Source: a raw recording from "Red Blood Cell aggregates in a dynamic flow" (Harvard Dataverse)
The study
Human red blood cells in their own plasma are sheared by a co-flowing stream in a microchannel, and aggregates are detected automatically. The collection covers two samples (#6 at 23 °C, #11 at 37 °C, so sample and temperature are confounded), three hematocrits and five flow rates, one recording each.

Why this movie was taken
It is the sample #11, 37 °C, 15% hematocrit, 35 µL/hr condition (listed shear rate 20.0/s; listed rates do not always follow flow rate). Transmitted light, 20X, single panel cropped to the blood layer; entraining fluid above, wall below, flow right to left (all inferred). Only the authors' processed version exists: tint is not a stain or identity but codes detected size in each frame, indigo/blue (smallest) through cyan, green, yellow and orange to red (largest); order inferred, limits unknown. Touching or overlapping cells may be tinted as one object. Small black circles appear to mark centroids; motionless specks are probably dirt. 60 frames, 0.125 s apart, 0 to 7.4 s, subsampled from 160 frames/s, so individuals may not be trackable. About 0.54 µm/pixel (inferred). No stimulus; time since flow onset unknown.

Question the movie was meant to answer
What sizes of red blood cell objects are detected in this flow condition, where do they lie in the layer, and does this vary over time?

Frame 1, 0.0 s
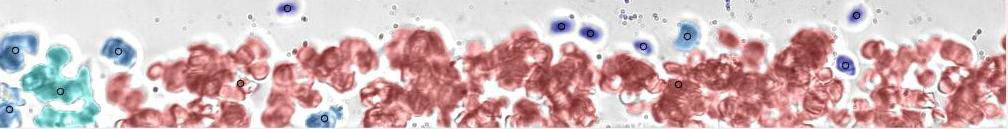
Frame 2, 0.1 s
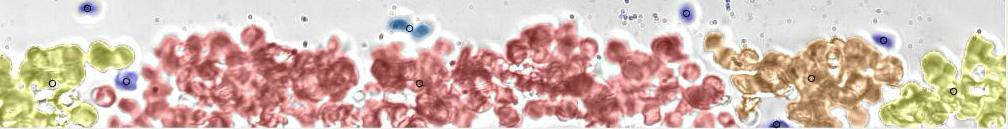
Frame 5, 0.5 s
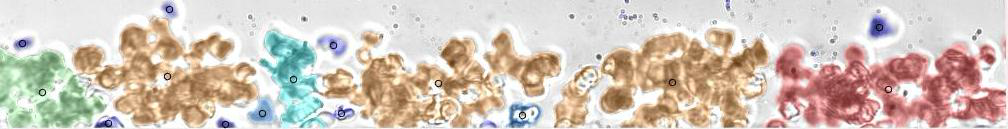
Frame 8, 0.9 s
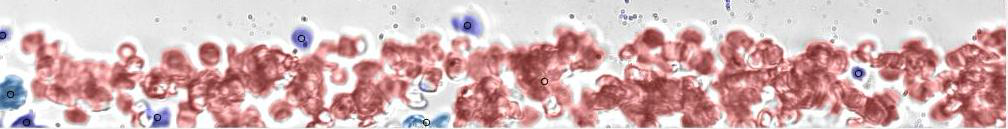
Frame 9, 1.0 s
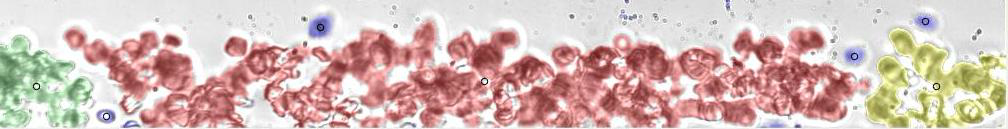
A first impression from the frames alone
The layer appears to be squeezed rather than depleted, and it approaches a spanning network as it packs. The notes measure thinning from about 42 to 35 µm while the projected filled fraction rises from about 70% to 82%. The products are nearly equal (about 29 µm of cell shadow per unit length in both cases), so projected cell content seems conserved while plasma space is lost. Full-length linkage goes from 3 of the first 28 frames to 11 of the last 32. Inference: the co-flow border moved toward the wall and pushed the network across a percolation-like threshold. Aggregate size would then be set by layer compression as well as by shear and proteins. Overlap in depth hides true cell number, and one recording cannot separate drift from chance.

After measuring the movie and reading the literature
Thinner blood layer looks denser and more connected
In one seven-second recording a flowing layer of red blood cells became about one fifth thinner while the cell shadow per unit length fell only about a tenth, so the picture looked more packed and more often joined end to end; a denser incoming stream or more overlap in depth explains this at least as well as squeezing, and randomly placed discs join up in the same way.

Human red cells in plasma run here as a thin stream beside a faster buffer. The first reader saw the stream narrow while cell shadow per unit length stayed nearly constant, and proposed that the buffer squeezes the layer toward a spanning network. The decisive tests, changing the stream ratio at fixed hematocrit with calibrated absorbance, cannot be run on these files.

What is seen, in one recording: width fell about 20%, from 45.2 to 38.0 µm, beyond slow fluctuation. Filled fraction rose from 0.82 to 0.90, less securely (p 0.064). Full-length linkage went from 3 of 28 to 10-11 of 32 frames, but the trend in linked extent is not significant. Conservation is approximate: projected content fell about 9%, flat after frame 11, and the early narrowing did lose content. Darkness per pixel inside the objects rose 10-12%, and darkness per length rose about 16% from frame 11, which partly meets the reader's own condition for refutation.

Speed showed no change beyond about 10%, with a shear of 19.6/s against the listed 20.0/s. The field is therefore renewed every four to nine frames: no network stays in view to be compressed, and only about 7-15 independent fields were recorded. I infer a narrower stream carrying a more concentrated stretch of blood, or more overlap in depth; one projection cannot separate these. Literal squeezing with plasma loss remains possible but has no direct support.

Siblings argue against a general rule. Thinning with packing recurs weakly in 1 of 4; in 10H_Q5 thinning came with slowing and depletion; 15H_Q7.5 thickened and packed together. Linkage rises with local content in 5 of 5, gradually, without a visible threshold.

One part of the idea survives. At matched content, narrower 120 px windows link more often in 5 of 5 movies with two robust border definitions, though in 2 of 5 with a third, and inconsistently with 80 px windows. Randomly placed discs without any attraction show the same: at about 26.5 µm of shadow, 94% linked in a 37 µm strip and 46% in a 45 µm strip. Projection and geometry could thus have produced this linkage pattern; binding is untested. All five movies come from one blood sample.

The record reports no such time course; the linked paper could not be opened. The nearest opened paper, PMC6053157 from the same group, already shows detected size rising with hematocrit and names local hematocrit variation, depth overlap and indistinct aggregates at 15% as limits. Drifting interface and delivered hematocrit are known in co-flows over longer times. What is left is a modest caution: detected aggregate size here depends on layer width and local concentration.

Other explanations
(1) Literal squeeze with plasma expelled: about 10%. For: width changes more than projected content. Against: cells are renewed every 4-9 frames, so no standing network is compressed; darkness per length rises from frame 11, partly meeting the reader's own refutation criterion; 10H_Q5 thins with depletion. (2) More overlap in depth, e.g. a tilted or curved interface in the 60 µm deep channel: about 20%. For: interior darkness rises; authors name overlap as a limitation. Against: does not by itself move the border; one projection cannot decide. (3) Chance passage of dense stretches: about 10% for width, higher for linkage. For: 7-15 independent fields, linked-extent p 0.27, fill p 0.064. (4) Detection or display artefact: below 5% for width. Specks fixed, background 226 to 225, interior sharpness 94.9 to 94.5. Percolation-like threshold: not shown. Window linkage rises gradually with fill (21, 66, 87, 96, 98% from 0.64 upward), and the smallest local gap content is the strongest correlate of linked extent (rho 0.57 v 0.51 for fill).

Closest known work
Nearest: PMC6053157 (opened, parts). Same two-fluid device, sample #11, flow rates; detected aggregate size rises with hematocrit, local hematocrit varies, overlap inflates size. Left as new: only the within-recording time course of width, fill and linkage, and the content-matched width dependence, which random discs reproduce. PMC9312500 (opened, passages): interface position and delivered hematocrit drift in a co-flow as cells sediment in the syringe; differs in 50% hematocrit, tens of minutes, no cell-level linkage. PMC8832033 (opened, passages): aggregated cells as a percolating gel in sedimentation; differs in whole blood, no shear stream, 3D imaging. PMC7142492 (search result only, not opened): interface variations in co-flowing pulsatile blood.

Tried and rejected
Speed-up as cause of thinning: no change seen beyond about 10%, while the method found a threefold slowing in 10H_Q5. Edge effect as cause of darkening: rejected, interior darkness also rises. Frame-level: linked extent unrelated to width alone (rho 0.00), -0.5 at fixed area. Mean-border window result depended on counting detached objects above the layer; replaced by two robust borders. Whole-layer flux extrapolates a linear profile from the lower 32 µm, because shifts above that were unreliable. Scripts that stopped part-way were rerun for the missing parts.

